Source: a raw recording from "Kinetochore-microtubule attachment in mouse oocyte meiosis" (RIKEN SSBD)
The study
The authors examine how kinetochore-microtubule attachments are regulated during meiosis I in mouse oocytes, asking about Aurora B/C kinase, phosphatase recruitment to kinetochores and the stretching of bivalents (paired homologous chromosomes).

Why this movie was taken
It is one raw recording of many, from a set in which the Aurora B/C inhibitor AZD1152 was added 3 h after nuclear envelope breakdown. The frame of addition is not recorded, and the set may include untreated controls, so this oocyte's treatment is unsure. It is one of two recordings in the session, probably consecutive parts. Left: fluorescence, mEGFP-CENP-C (green, kinetochores) and H2B-mCherry (magenta, chromosomes), a confocal maximum projection of 17 planes 1.5 µm apart, so depth is lost. Right: transmitted light, middle plane only. 43 frames, about 5.07 min apart, 0 to 212.7 min from the start of the recording; the meiotic stage at the start is not recorded. Field 30 µm, 0.119 µm per pixel. One frame is missing (black). Whole-field jumps are probably microscope re-centring. Smoothed, gamma 0.8, fixed contrast per channel; bleaching uncorrected. Microtubules and Aurora B/C are not labelled.

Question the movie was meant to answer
How do chromosomes and their kinetochores change in arrangement and position over time in this oocyte, and does anything differ if Aurora B/C is inhibited?

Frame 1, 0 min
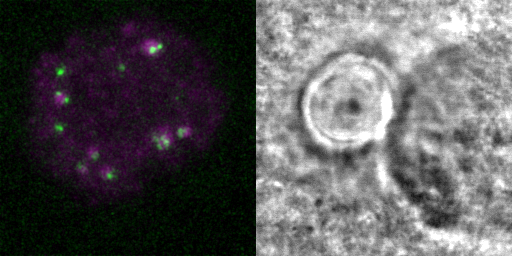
The system is a mouse oocyte at meiosis I, which must separate paired homologues. Its 20 bivalents each carry four sister kinetochores, with each sister pair normally acting as one unit. From other work, after nuclear envelope breakdown the bivalents condense and gather, a spindle assembles without centrioles, and kinetochores move from lateral to end-on microtubule attachments over several hours. Aurora B/C destabilises incorrect attachments, while recruited phosphatases oppose it as bivalents stretch. The experiment asks how inhibiting the kinase alters this, though this oocyte's treatment is unknown.

Here the oocyte still appears to be at the germinal vesicle stage, before breakdown. H2B-mCherry, including a probable unincorporated pool, fills a rounded territory about 22 µm across, which suggests that an envelope still confines it. A large spherical nucleolus, about 10 µm wide, remains in transmitted light. CENP-C marks scattered foci far fewer than 80, several grouped on H2B-rich patches, probably because centromeres cluster in heterochromatin and foci overlap in projection. No compact bivalents or metaphase plate are visible. If this reading is right, AZD1152, due 3 h after breakdown, has probably not been added, and the kinetochores have not yet met spindle microtubules.

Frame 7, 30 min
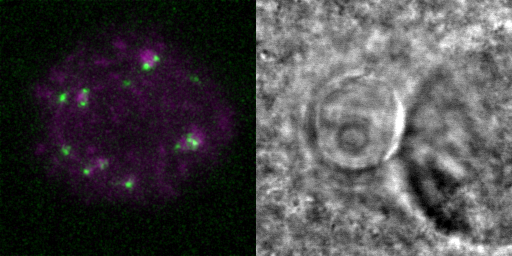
The oocyte stays in prophase arrest, or in the last stretch before germinal vesicle breakdown. H2B-mCherry remains confined to the same rounded territory, and the nucleolus keeps its roughly 10 µm diameter, so envelope breakdown and spindle attachment have not visibly begun.

Within the nucleus, the centromere clusters are mobile. A CENP-C doublet shifts from one side of a neighbouring focus to another while staying a few micrometres from it. A separate H2B-rich cluster changes position around the large multi-focus group, then seems to join or overlap it by 25 min. These slow, individual displacements probably reflect chromatin moving inside the nucleus, plus some nuclear rotation. In other oocytes, cytoskeletal forces transmitted through the envelope agitate chromatin before breakdown.

Several foci lie near the nucleolar outline, though projection cannot prove contact. The nucleolar rim loses contrast, which could be early disassembly, but a focal shift in this single plane would look the same. H2B shows no clear progressive condensation into bivalents.

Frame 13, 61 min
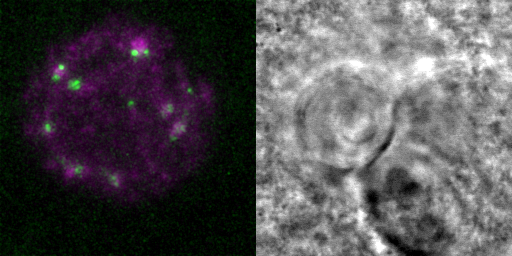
The oocyte still shows no sign of breakdown: H2B-mCherry stays confined without resolving into bivalents, and the nucleolus persists. Its rim regains contrast from 41 to 56 min before fading again, so the fading I noted earlier was probably a focal shift rather than disassembly. H2B-mCherry brightens slowly and evenly, probably as more protein is made and imported, without becoming patchier.

The nuclear boundary is not rigid, however. The chromatin outline becomes lobed from about 41 min. One notch deepens to about 3 µm at 51-56 min, then is partly smoothed, to about 2 µm, at 61 min. A large round inclusion in transmitted light, probably an oil droplet left by microinjection, has its rim beside the notch and may be pressing on the nucleus. Cytoskeletal forces could also contribute, since actin-driven activity moves both nuclei and injected oil droplets in mouse oocytes (PMC7054987). Because the notch recedes, it does not by itself signal rupture.

Inside, the CENP-C doublet makes roughly a half-turn around its neighbouring focus, a local rearrangement that whole-nucleus rotation alone would not explain. The two H2B-rich clusters that I thought had joined separate to about 5 µm by 46 min, then approach again, so they had overlapped or touched only temporarily. With the envelope apparently intact, this motion cannot be read as kinetochore–microtubule attachment or an Aurora B/C effect.

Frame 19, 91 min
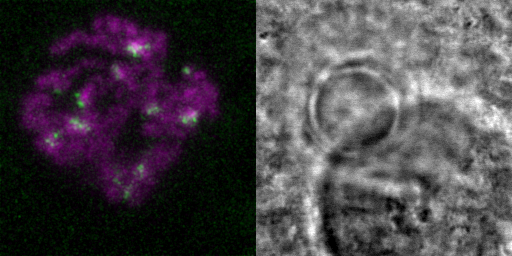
The oocyte is probably leaving prophase arrest: its chromatin is condensing while the nucleus still holds its contents. H2B-mCherry turns patchy by 86-91 min, when signal-poor gaps open inside the territory. This change in texture is better evidence of condensation than brightness, which has climbed steadily since about 30 min and probably includes newly imported histone. A haze of H2B and CENP-C still fills the nucleus at 91 min, so breakdown is near but not yet evident. Individual bivalents are not resolved.

The indentation, nearly gone at 66 min, returns on the same side by 71 min and deepens from about 3 to 4 µm, leaving a lobed mass still about 22 µm across. It again lies beside the large round inclusion, which may be denting a softening nucleus, with cytoskeletal force as the alternative.

The centromere clusters also loosen. Compact CENP-C foci become strings and groups of smaller, dimmer spots, including a roughly 4 µm row at 86 min that has regrouped by 91 min. Condensing chromosomes could separate them, and external pulling could stretch them; microtubule attachment remains unproven.

The 10 µm sphere stays sharp-edged within the H2B territory, as a nucleolus would in a nucleus that has not yet broken down.

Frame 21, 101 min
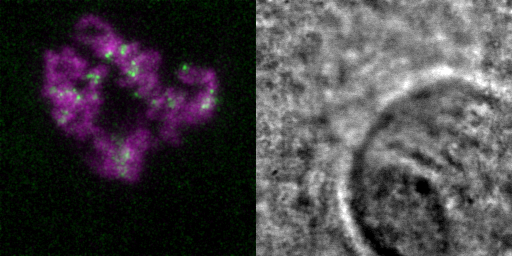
The oocyte goes through nuclear envelope breakdown, most likely between 91 and 96 min. At 96 min the faint haze of H2B-mCherry and of CENP-C between chromatin masses has fallen away, leaving a central void, which suggests that unbound nuclear protein has escaped through an opened envelope. At 101 min CENP-C starts to coat whole chromosome arms as well as centromeres. The envelope had probably kept a surplus cytoplasmic pool of the tagged protein away from chromatin, and this pool now reaches it.

The territory is still about 22 µm across at 96 min, then the chromatin abruptly draws in to about 21 by 17 µm at 101 min and resolves into thick strands, including a small loop at its edge. CENP-C foci are more numerous and separate, but most bivalents still overlap.

The 10 µm sphere shrinks to about 8 µm and fades at 96 min, and is gone at 101 min. The same kind of sphere fades at this step in sister oocytes of the set, so this is probably the nucleolus dissolving.

Addition of AZD1152 3 h after breakdown would fall near 275 min, after this recording ends, making these changes independent of the inhibitor.

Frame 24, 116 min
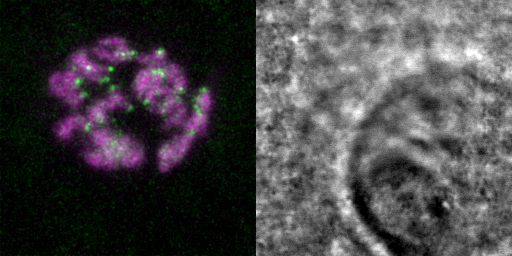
The oocyte is individualising its chromosomes in the first minutes of prometaphase, while CENP-C floods their arms. Arm-wide CENP-C, relative to H2B, rises about two and a half fold between 101 and 111 min and then levels off, so the chromosomes glow along their whole length around the brighter kinetochore foci. Surplus tagged CENP-C from the cytoplasm is probably binding chromatin nonspecifically now that no envelope excludes it; whether the untagged protein does the same is unknown.

The connected chromatin mass splits into separate, smooth-edged bodies with nearly H2B-free gaps, as condensation continues. The edge loop persists as a ring about 4 µm across, with CENP-C at one end, and then looks flatter by 116 min; it is probably a ring bivalent held by two chiasmata, tilting or compacting. A rod-like body separates along one flank. Other bivalents remain clumped.

The whole group draws in from about 21 by 17 to 20 by 16 µm. Several kinetochores now border the central gaps, while others lie outside. In other mouse oocytes, microtubules first assemble into a spherical, apolar spindle (PMC12457643), so inward kinetochores could be making lateral contacts with such a mass, but projection and unlabelled microtubules leave this a guess.

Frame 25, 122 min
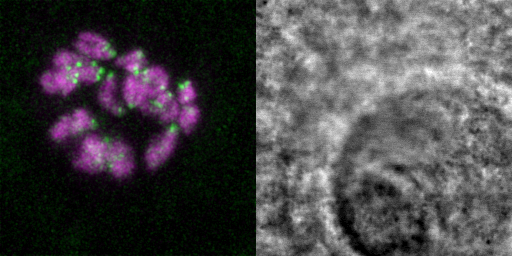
The oocyte continues to individualise its bivalents in early prometaphase, and its kinetochores become easier to assign to chromosome ends. The strand on one flank breaks into three bodies within this interval, and the CENP-C spot at its former junction now caps the end of the lowest one. I was therefore wrong to treat this strand as one rod-like body; it was probably several chromosomes in a row. The ring bivalent is compact with its hole nearly closed and CENP-C still at one end, which fits compaction or tilting.

Terminal CENP-C is expected of mouse chromosomes, whose centromeres lie near one end. One slender body has foci at both ends, about 4 µm apart, as a bivalent under opposing pull might, but an untensed or overlapping pair could look the same.

The group, still roughly 18 µm across, keeps its central void, with several kinetochores facing it. This fits chromosomes arranging around a microtubule mass, as in other mouse oocytes, but no plate has formed.

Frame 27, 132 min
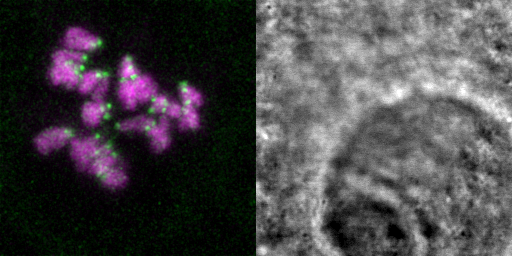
The bivalents are turning their kinetochores toward the interior of the group, with arms splayed outward, a layout that suits early prometaphase. In other mouse oocytes, kinetochores lie toward a central microtubule ball while arms are pushed to its surface, later forming a ring-shaped belt. Here most CENP-C foci now cap inner ends and face the chromatin-poor centre.

A two-lobed body proves to be two chromosomes, whose centres separate steadily from about 2.5 to 6 µm, each keeping CENP-C on its inner side. One has two foci about 1 µm apart on the same side, so its homologous kinetochores may not yet be oriented to opposite poles. Meanwhile a thin, dim strand extends into the centre, reaching about 4 µm with CENP-C at its tip, probably pulled by its kinetochore, though tilting could contribute.

The slender body with foci at both ends becomes obscured by neighbours, so its possible tension remains untested. No plate has formed.

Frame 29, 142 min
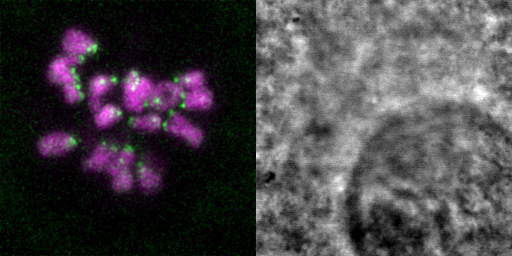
The oocyte keeps organising its bivalents into a rosette, with kinetochores inward and arms outward, as expected in early prometaphase. Along two flanks CENP-C foci now line up along the inner edge; in the lower clump they form a row at 137 min, then the chromosomes fan apart by 142 min. Kinetochores probably gather on a central microtubule mass that pushes the arms outward, though microtubules are unlabelled. The group remains about 20 µm across with no plate.

The surplus CENP-C that coated the arms after breakdown is now leaving them: arm signal relative to H2B is down by about a third from its peak, while kinetochore foci do not dim, so bleaching alone does not explain it.

The thin central strand I read as one chromosome's pulled tip now looks like a separate short bivalent. It carries CENP-C at both ends, and the spacing falls from roughly 4 to 3 µm. This argues against steadily increasing stretch, although tilting could shorten it in projection. Its slender neighbour carries two foci about 1.5 µm apart at its inner end, so both homologues' kinetochores probably still face the same side. With breakdown at 91-96 min, this variability precedes any inhibitor.

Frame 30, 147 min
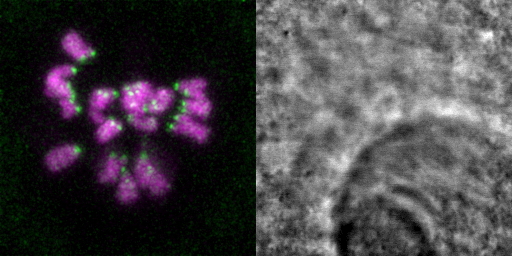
The oocyte continues to sort its bivalents into the prometaphase rosette, and neighbours now come apart into separate units. The top chromosome pulls away from the one below, opening a clear gap, while the lower clump resolves into a fan whose members taper toward inward CENP-C foci. This taper suggests that kinetochores lead while arms trail, probably through microtubule contact, although tilt could also narrow the tips.

On the opposite flank, the slender bivalent draws alongside two others, so their CENP-C foci form a column along the inner edge. Its own two foci still share that side, about 1.2 µm apart, so biorientation is not evident.

The central clump carries several foci over its chromatin rather than at its rim. These bivalents may lie above or below a central microtubule mass, with kinetochores seen face-on in projection. The short central bivalent, now partly overlapped, shows no lengthening. The group remains about 20 µm across, without a plate.

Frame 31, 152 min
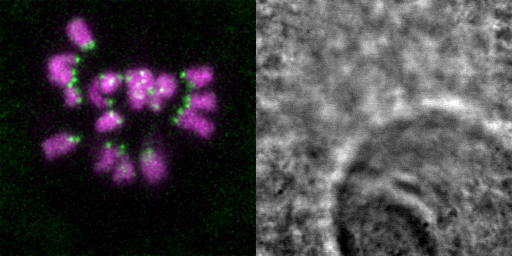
The oocyte continues early prometaphase, with bivalents separating from their neighbours while their kinetochores stay turned inward. On one flank, a continuous CENP-C streak about 2 µm long resolves into three foci roughly 0.8 µm apart. These were probably adjacent kinetochores blurred together by motion or overlap. On the opposite flank the three chromosomes fan apart, mostly at their outer arms, while their foci keep a column along the inner edge, as kinetochores lined up on a shared microtubule surface might.

Beside the central clump, a dim curved chromosome pulls clear of the bivalent below and now shows CENP-C at its freed end. The short central bivalent can no longer be followed among its neighbours.

Paired foci show no common stretching: the top bivalent's pair narrows from about 1.3 to 0.8 µm, while one near the centre widens from about 1.0 to 1.3 µm. Tilting could explain both, so sustained biorientation is not evident. The group stays about 20 µm across, without a plate.

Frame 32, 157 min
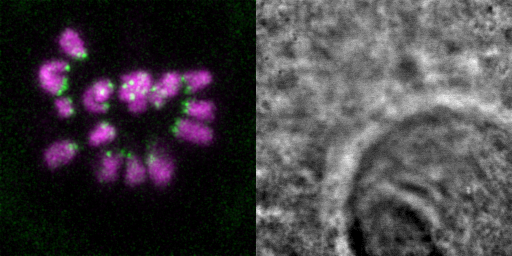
The oocyte keeps spacing out its bivalents in early prometaphase, while their kinetochores stay turned inward. On one flank a small bivalent separates from its large, C-shaped neighbour and carries two CENP-C foci of its own. The three foci I described as resolving at 152 min stay with the larger body but blur again into a streak about 2 µm long, so that was not a lasting separation.

On the opposite flank, the shared CENP-C column splits into groups, each beside one of three increasingly separate chromosomes. The kinetochores still line the inner edge, so any common microtubule surface probably persists while neighbours move apart along it. Clearer gaps also open in the lower fan and around the curved chromosome.

Inward-facing pairs remain close: the top bivalent's foci are about 0.7 µm apart, and the lower flank bivalent's are similar. Sustained stretching is therefore still not evident, though tilt hides depth. The group spans about 20 µm, without a plate.

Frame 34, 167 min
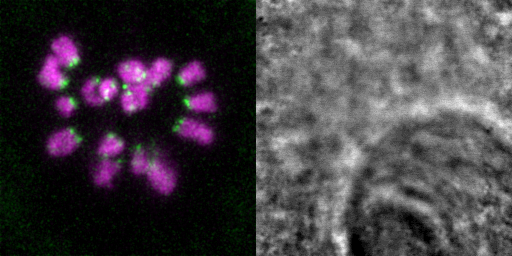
The oocyte is still loosening its prometaphase rosette into individual bivalents, but the spacing is not one-way. On one flank the uppermost of three bivalents pulls off the central clump, so all three now stand apart with CENP-C on their inner ends. The clump itself splits into an upper and a lower body beside an oblique strand. Elsewhere neighbours regroup: the middle member of the lower fan joins the outer one, and a small interior bivalent moves about 1.8 µm outward to touch the fan. On the flank opposite the three bivalents, the top bivalent closes on the C-shaped body below, and by 167 min the two touch. Bivalents probably slide over a shared microtubule mass rather than simply being pushed apart.

The C-shaped body keeps CENP-C on both arms, still about 2.4 µm apart; its upper focus now lies beside the incoming bivalent's pair, so the new compact outline is a contact between neighbours rather than a reorientation. The lower flank bivalent's inward pair widens from about 0.6 to 1.2 µm, while a small neighbour's pair merges, so sustained biorientation is still not evident. No plate has formed.

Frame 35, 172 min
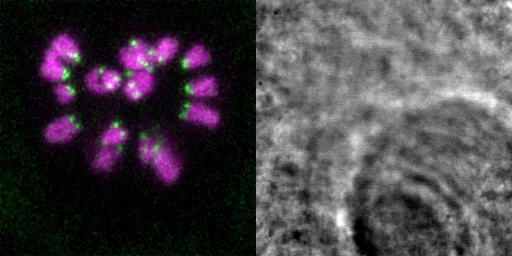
The oocyte remains in the prometaphase rosette, with most bivalents keeping their kinetochores inward while neighbours continue to regroup. Allowing for a field-wide shift of roughly 1.5 µm, the top bivalent on one flank moves inward by a further 1 µm or so and presses onto the one it already touched, leaving no gap in H2B between them. Together they make a C-shaped outline with CENP-C groups on both inner ends, still about 2.3 µm apart.

In the central clump, the upper body seems to rotate. A CENP-C focus that lay over its chromatin now caps its outer edge, about 2.6 µm from the cluster at the inner edge, up from roughly 1.8 µm. This could be an early biorientation attempt, but tilt or two overlapping bivalents could explain it. Stretching is not shared: the lower body's foci come closer, from about 1.7 to 1.2 µm.

The opposite flank's three bivalents stay in their column, probably held at a common microtubule surface. No plate has formed.

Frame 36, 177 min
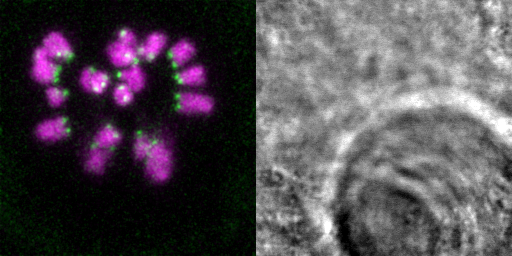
The oocyte keeps resolving its rosette into separate bivalents in early prometaphase, and the central clump shows how overlap can mimic tension. Its lower body splits into an elongated chromosome, with one CENP-C focus capping its tip, and a small round bivalent whose two foci remain about 1.3 µm apart. At its upper body, the outer focus now sits on a protruding lobe. Probably both were overlapping bivalents, so the biorientation attempt I suggested at 172 min is less likely.

The whole rosette turns by about 3°, which carries the three bivalents on one flank along together. Within that shared motion the uppermost and middle bivalents come only about 0.5 µm closer, and the lower two keep their spacing, so the CENP-C column becomes more compact mostly because the uppermost bivalent's foci spread along the inner edge, from about 0.4 to 1.3 µm. That spread could reflect homologues being drawn apart or simply rotation. The shared turn would fit chromosomes held on one microtubule mass, though neither it nor motors are labelled. The other two pairs barely change, so stretching is not general. No plate has formed.

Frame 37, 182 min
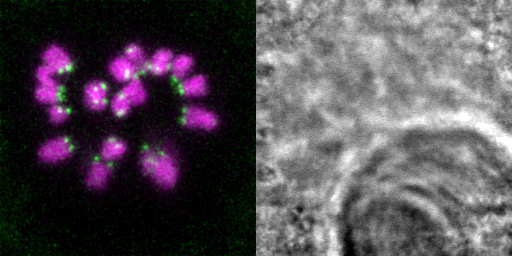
The oocyte keeps shuffling its bivalents around the prometaphase rosette, and recent contacts prove reversible. After allowing for field drift, the compact CENP-C column on the three-bivalent flank divides: the upper two bivalents' kinetochores crowd into one streak, while the lowest bivalent's pair sits apart. The uppermost approaches its neighbour in the clump it had left, so its widened foci at 177 min more likely reflected rotation than lasting tension.

On the opposite flank, the C-shaped outline opens inward: its two CENP-C groups move from about 2.2 to 3.1 µm apart, although chromatin still joins them outside. Kinetochores probably slide along a shared microtubule surface faster than the touching arms part.

In the central clump, the upper protruding lobe separates further, supporting two overlapping bivalents. The small bivalent's end foci widen from about 1.4 to 2.0 µm, possibly stretching, but its neighbour's tip focus may now overlap it. Other pairs narrow or hold, so stretching is not general. No plate has formed.

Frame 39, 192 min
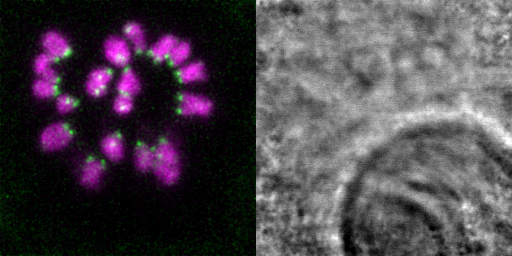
The oocyte has almost finished separating its bivalents: about 18 bodies can now be counted, close to the expected 20. A mass opposite the central clump splits into two, and the C-shaped outline shows three lobes, so it was probably three neighbours. Its two main CENP-C groups move from about 3 to 4 µm apart. The whole group spreads by roughly 2 µm along one axis, possibly as an unlabelled microtubule mass grows, while most kinetochores still face inward.

Tension remains uneven. On the three-bivalent flank, the lowest bivalent's foci separate steadily along the inner edge, from about 1.1 to 1.6 µm, as homologues moving apart over a microtubule surface might. A bivalent leaving the central clump has CENP-C at both ends, but their roughly 3 µm spacing does not grow. The small clump bivalent's foci hold near 1.8 µm, weakening the stretching suggested at 182 min.

No plate has formed, though a ring-shaped belt viewed end-on could look like this projection.

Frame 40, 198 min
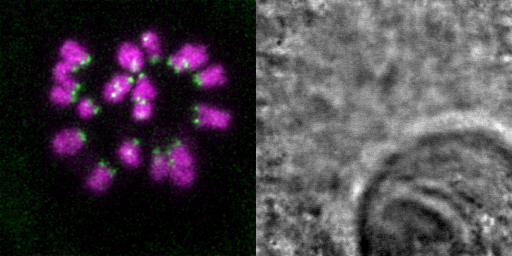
The oocyte holds its prometaphase rosette, with bivalents shifting locally while most kinetochores keep facing the interior. The outward spread has paused: after allowing for a shared drift of about 2 µm, the group still spans about 21 by 19 µm.

Some neighbours still move relative to each other. On the three-bivalent flank, the uppermost bivalent now fully overlaps the neighbour it had approached, so the two share one outline with several CENP-C foci along its inner edge. The lowest bivalent instead moves away from the one above, their centres going from about 4 to 5 µm apart and their nearest kinetochores also parting. The kinetochores therefore probably travel with their chromosomes along a shared, unlabelled microtubule surface. The two bodies that split by 192 min on the far side stay distinguishable, but the new overlap shows that "almost finished separating" was too strong.

Sustained stretching remains unsupported. The lowest bivalent's foci stay about 1.6 µm apart instead of widening further, and the central clump's end-to-end spacings barely change. This suggests that homologues are not yet under steadily increasing opposing pull, although depth is hidden. No side-on plate is visible.

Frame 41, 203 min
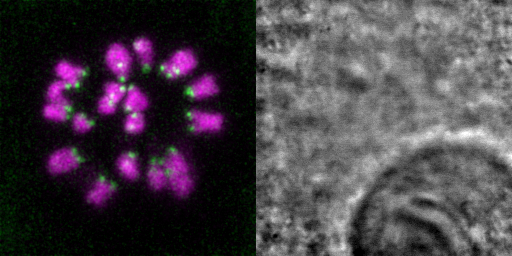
The oocyte holds its prometaphase rosette as a mechanically coupled unit. Most bivalents turn together by roughly 5° while the group stays about 21 by 20 µm. The turning probably reflects attachment to a shared, unlabelled microtubule mass, although rolling of the whole oocyte would look the same.

On the three-bivalent flank, the middle one departs from this shared motion. It slides just under 1 µm toward the lowest, so their centres go from about 4.8 to 3.9 µm apart, and a gap opens above it. The parting at 198 min was therefore reversible. The lowest pair's CENP-C foci stay about 1.6 µm apart.

The bivalent next to the central clump draws out a tapered inner end: its CENP-C streak resolves into two foci, from about 0.8 to 1.7 µm apart, the leading one on the protruding tip. Its kinetochore is probably being pulled inward, though tilting could contribute. Its clump neighbour's end-to-end foci narrow instead, from about 2.7 to 2.2 µm, so stretching is not shared. No side-on plate is visible.

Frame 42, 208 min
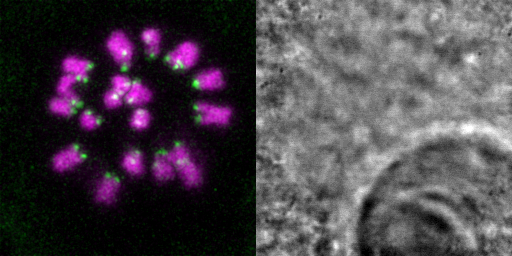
The oocyte keeps its prometaphase rosette, but the central bivalents loosen from their neighbours. After allowing for a shared drift of just under 1 µm, the bivalent with the tapered inner end moves outward by roughly 1 µm, parting from the clump. Its CENP-C foci stay about 1.7-1.9 µm apart with one still capping the tip, so a continuing inward pull, as I suggested at 203 min, is less likely to dominate. A tethered kinetochore with its arms pushed outward would fit, as would tilt.

The small clump bivalent also separates from the body above it: their nearest kinetochores go from about 1.1 to 1.8 µm apart. The clump's two larger bodies stay together, and the left one becomes clearly two-lobed, through shape change, rotation or overlap.

Stretching remains uneven. Both larger bodies' end-to-end foci shorten slightly, and the lowest bivalent on the three-bivalent flank narrows from about 1.7 to 1.3 µm, arguing against steadily increasing opposing tension, although depth is hidden. No side-on plate is visible.

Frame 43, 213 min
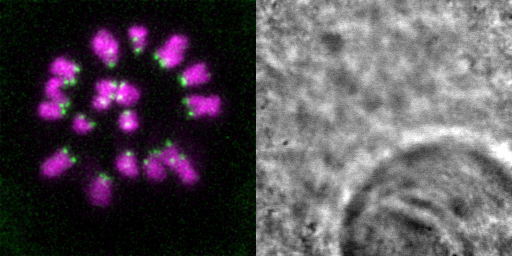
The oocyte ends the recording in a prometaphase rosette, its bivalents still linked mechanically. After allowing for a shared drift of about 1.2 µm, most turn together by roughly 3°, continuing a slow turn of about 20° in the same sense since 162 min, with a brief reversal at 187-198 min. The group stays about 21 µm across. A common, unlabelled microtubule mass probably carries them, unless the oocyte itself rolls.

Local changes again fall short of sustained tension. In the central clump, one large bivalent's CENP-C foci close from about 2.3 to 1.5 µm while its neighbour's widen slightly, and both sets now face each other across a narrow cleft, as rotation or tilt could produce. The outer bivalent with CENP-C at both ends shortens most clearly, its foci falling from about 2.2 to 1.3 µm after 2.7 µm at 198 min, so it is turning end-on or losing any opposing pull. The lowest bivalent on the three-bivalent flank nears the middle one slightly, and its foci return to about 1.6 µm, so the last narrowing was fluctuation.

No side-on plate or homologue separation appears. With breakdown at 91-96 min, about 2 h have passed, so this is probably pre-inhibitor behaviour and cannot test Aurora B/C's role.

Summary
A mouse oocyte must gather 20 bivalents around an acentrosomal spindle and orient homologous kinetochores to opposite poles. Here it begins before nuclear envelope breakdown. At 0-61 min, H2B-mCherry fills a confined 22 µm territory around a 10 µm nucleolus while CENP-C clusters move within it. The chromatin turns patchy by 86-91 min, and the envelope breaks down at about 91-96 min: the nuclear haze of H2B and CENP-C is lost and the nucleolus fades at 96 min, and by 101 min the chromatin has drawn in and the nucleolus is gone. CENP-C then coats whole chromosome arms, peaking at 111-116 min and declining to a low plateau by about 198 min, while kinetochore foci persist. By 116-122 min chromosomes begin to separate from one another. From 132 min they form a rosette, kinetochores mostly inward and arms outward, probably around an unlabelled microtubule mass. Until 213 min the bivalents loosen, touch and part again while the group widens and slowly turns by about 20°, ending as about 18 countable bodies roughly 21 µm across. CENP-C pairs widen and narrow without common, sustained stretching. No side-on plate or homologue separation appears; an end-on belt remains possible.

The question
The movie answers it partly. It shows the rearrangement clearly: few centromere clusters in confined chromatin (0 min), condensed, partly joined chromosomes with scattered kinetochores (116 min), then inward-facing kinetochores on increasingly separate bivalents (152, 182 and 213 min). Attachment type, tension and biorientation stay uncertain because microtubules are unlabelled and projection hides depth.

It does not answer the Aurora B/C question. With breakdown at 91-96 min, inhibitor would be due near 275 min, after this recording ends. It is then an untreated early-prometaphase baseline of about 2 h. Sister oocytes of the set vary: one (L1) shows bivalents stretched to about 4.5 µm between end kinetochores by about 1.7 h after its breakdown, and 6.5 µm half an hour later, while two others still show a rosette beyond about 2.5 h. The lack of stretching here is therefore not evidence of a defect. The probable continuation, its treatment record and matched controls would be needed.

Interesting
1. The bivalents slide reversibly within a rosette that turns as a whole: on the three-bivalent flank, neighbours part and approach between 177 and 213 min, kinetochores still inward. In other mouse oocytes chromosomes congress along the surface of a spherical spindle into a prometaphase belt (PMC12457643), so lateral contacts on such a surface could explain this. I am moderately confident of the motion, less of the cause. Test: 3D tracking with labelled microtubules, plus CENP-E or kinesin-5 inhibition.

2. Many homologous kinetochore pairs appear to face the same side for tens of minutes, usually 0.6-1.7 µm apart. This could be a normal stage before biorientation, leaving errors to correct. My confidence is low to moderate because of tilt and overlap. Test: faster 3D imaging with spindle poles marked, and cold-stable microtubule staining.

3. CENP-C spreads over the arms within minutes of breakdown and then clears, in this oocyte and its three sisters, while kinetochore foci do not dim. Surplus tagged protein may bind chromatin once the envelope opens and then be displaced. I am confident of the signal, unsure whether untagged CENP-C behaves this way. Test: antibody staining of uninjected oocytes and a dose series of the tagged protein.

4. Before breakdown, the nuclear outline indents (deepest at 51-56 min, again from 71 min) beside a large inclusion that is probably an oil droplet, and a CENP-C doublet makes a local half-turn by 61 min. The inclusion or cytoskeletal forces may deform the nucleus and stir the chromatin. I am fairly confident of the motion, unsure of its source. Test: label the envelope and depolymerise actin or microtubules separately, in oocytes without droplets.

